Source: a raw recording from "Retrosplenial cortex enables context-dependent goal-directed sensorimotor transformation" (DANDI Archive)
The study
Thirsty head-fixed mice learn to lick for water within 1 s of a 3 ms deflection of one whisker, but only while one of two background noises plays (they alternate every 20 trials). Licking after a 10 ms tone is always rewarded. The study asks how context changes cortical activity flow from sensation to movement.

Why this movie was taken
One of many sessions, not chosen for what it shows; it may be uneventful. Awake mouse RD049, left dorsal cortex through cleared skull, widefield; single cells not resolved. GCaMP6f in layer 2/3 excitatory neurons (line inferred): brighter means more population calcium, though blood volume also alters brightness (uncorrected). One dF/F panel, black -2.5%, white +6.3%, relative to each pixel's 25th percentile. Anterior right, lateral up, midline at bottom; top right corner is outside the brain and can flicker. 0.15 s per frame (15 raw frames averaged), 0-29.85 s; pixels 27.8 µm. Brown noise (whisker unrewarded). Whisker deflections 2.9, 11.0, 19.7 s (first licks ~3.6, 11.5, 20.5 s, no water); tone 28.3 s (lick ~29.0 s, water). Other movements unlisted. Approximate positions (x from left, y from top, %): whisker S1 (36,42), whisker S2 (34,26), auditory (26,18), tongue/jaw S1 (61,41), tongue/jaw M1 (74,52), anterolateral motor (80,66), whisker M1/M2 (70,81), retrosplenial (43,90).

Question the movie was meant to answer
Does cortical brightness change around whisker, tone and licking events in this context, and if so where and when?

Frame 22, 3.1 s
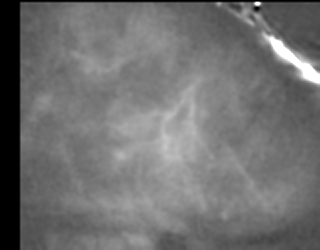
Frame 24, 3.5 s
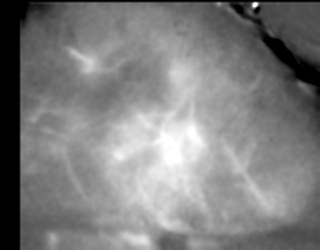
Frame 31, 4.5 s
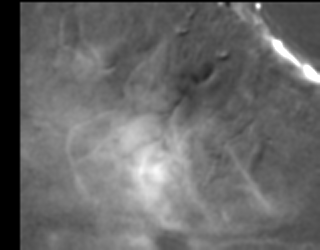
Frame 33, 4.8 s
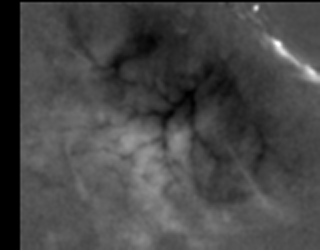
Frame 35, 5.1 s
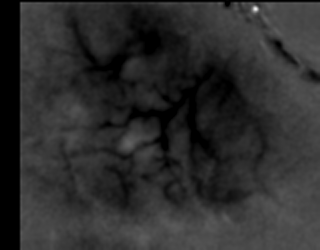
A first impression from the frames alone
Limb-trunk cortex surges before the lick to both unrewarded touch and rewarded tone, and its focus then moves posteromedially. Seen: limb-trunk calcium becomes the strongest signal before the lick after the first and second touches and the tone (3.3-3.5, 11.3, 28.8 s). After the third touch it also rises before the lick (20.1-20.3 s), but from an already active state. The focus then shifts from an anterior patch to a posteromedial one at 4.2-4.5, 12.3-12.8 and 21.3-21.8 s, and partly at 29.4 s. After the second touch the anterior focus falls while the posteromedial one rises, so slower decay alone cannot explain the shift. Inference: a stereotyped postural or paw action, or its preparation, may be part of the response whatever the cue and rule. This matters for a study of sensation-to-lick flow, because the largest calcium signal is not in a licking area. The control mouse is reported to lack this limb surge.

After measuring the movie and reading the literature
Paw-area activity joins, but isn't tied to, licking
In 3 of this mouse's 4 lick responses the strongest brightening before the tongue reached the spout was over front-paw cortex, but only 8 of 15 responses across five recordings showed this and the same area often lit up with no cue, so it may well report body movement, which was not filmed.

What would decide the cause, paw or trunk video with blood-volume correction, was not available: the paper's cameras filmed the face. The observation itself holds in the main movie. Limb cortex, close to the paper's forepaw S1 position, is the strongest pre-lick area in 3 of 4 responses: +5.7, +3.0 and +5.0%. After the third touch retrosplenial cortex slightly exceeds it, because the limb area was already active before the touch.

Across five GCaMP movies from four mice the claim narrows. The limb patch is strongest before the lick in 8 of 15 lick trials; its mean rise exceeds 1% in 11 of 15, and reaches the 90th percentile of its own clip in 7 of 15. RD052 shows it in 0 of 2, with very short latencies. The one GFP mouse shows 0 of 3, and its limb excess over surround stays at or below 1.2% against 2.6-3.7%. So blood and image motion are unlikely to make the surge, on one control mouse.

Nor is it specific to cue-evoked licking. Of 32 limb peaks, 14 lie near a cue answered by a lick, 1 follows a no-stimulus trial without lick response, and 17 lie elsewhere; unlisted licks may account for some. On the other side, limb cortex barely rose within 1 s in RD049's two no-lick trials. Onset coincides with brain-edge displacement in 6 of 15 lick trials, all in two movies; in the other 9 the proxy was late or silent, so the motion evidence is partial. The paper gives jaw opening at 103 ms in rewarded-context whisker trials, so 'before the lick' means before spout contact, not before movement. Muscimol in forepaw S1 did not significantly change lick probability. Limb or trunk movement with feedback is the likeliest source, by inference.

The posteromedial shift is clear after 3 of 3 touches (1.9-3.7 points). After touch 2 the posteromedial patch rises while the anterior one halves, which slow decay cannot do. But a shift above 1 point occurs in only 3 of 9 other GCaMP lick trials and in 2 of 3 GFP trials, because the anterior patch darkens first. I therefore do not claim a general sequence.

The source analyses mainly the first 120 ms and allows for a late movement component. Nearest in print is PMC8285666: limb/trunk activity before licking, which narrows to ALM when jaw-movement trials are removed; PMC7142160 ties forelimb-cortex activity to tracked body movement. The surge is thus of a known kind; only the order in three events would be new.

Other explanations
(1) Preparation that is part of the response, about 15%. For: begins 0.25-0.4 s after the cue in the main movie, before spout contact; weak in RD049's 2 no-lick trials. Against: 17 of 32 peaks away from a listed cue; the paper's jaw opening at 103 ms in rewarded-context whisker trials means contact is not movement onset; forepaw S1 muscimol had no significant effect on lick probability, though that does not test limb preparation itself.
(2) Blood or image motion as source of the surge, about 5%. For: uncorrected signal, embossed texture, edge flicker; GFP limb brightness alone reaches 2.1% once (7.95 s). Against: that GFP peak exceeds surround by only 0.4; no focal limb rise in 3 GFP trials. One GFP mouse only; whether it moved its paws is unknown.
(2b) Same source for the SHIFT: live. GFP late minus early -0.63, -1.07, -1.28; its anterior patch darkens while the posteromedial stays about 1-1.5%.
(3) Slower posteromedial decay: cannot explain the rise in frames 81-83; 1 event shows this cleanly.
(4) General arousal or brain-wide movement signal, about 10%. For: RSP or whisker areas are strongest instead in 7 of 15 lick trials. Against: limb excess over surround up to 3.7%.

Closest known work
Nearest: PMC8285666 (Esmaeili 2021, passages opened): wide-field imaging, whisker-to-delayed-lick task; widespread rise before the response cue in motor areas, PPC and 'limb/trunk areas', selective to hits of experts, more localised to ALM in trials without preparatory jaw movement; tdTomato controls. Same: limb/trunk cortex rises before licking and depends on movement. Differs: delay, averages, no background-noise rule. PMC7142160 (passages opened): texture discrimination with forelimb and back movement tracked; experts move before the response cue, with large activity including forelimb cortex. PMC7332290 (passages opened): cued licking, hindlimb movement tracked, GCaMP maps correlate with limb and face movement. PMC6768091 (Musall 2019) not available; from memory only. LEFT AS NEW: only the forelimb-then-posteromedial order, 3 events in one clip, with a smaller same-sign shift in GFP.

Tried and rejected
Texture energy as movement proxy: correlation with limb signal 0.40-0.61 in GCaMP, 0.08 in GFP, but texture also follows brightness. Edge metric: correlation 0.04 in RD049's second clip, 0.22-0.52 elsewhere; fails as a general motion measure. Peak-pixel tracking was captured by midline strips at y=204, so fixed patches and a tighter window were used. Last-frame events (RD055 and RD039 tones) were not measured for the shift. RAW DATA HANDLING: 0.15 s averaging cannot resolve order within the first 120 ms and puts about 0.15 s uncertainty on every onset, but cannot make a focal patch. Subtracting each pixel's 25th percentile is a constant, so rises are unaffected. The display ceiling caps limb values near 6.3 in the main movie (more than 2% of pixels only in frame 200), which can flatten peaks. Imaging through skull blurs focus size. Clips are 30-s excerpts, so counts are small and window percentiles include the events themselves. Two scripts failed.

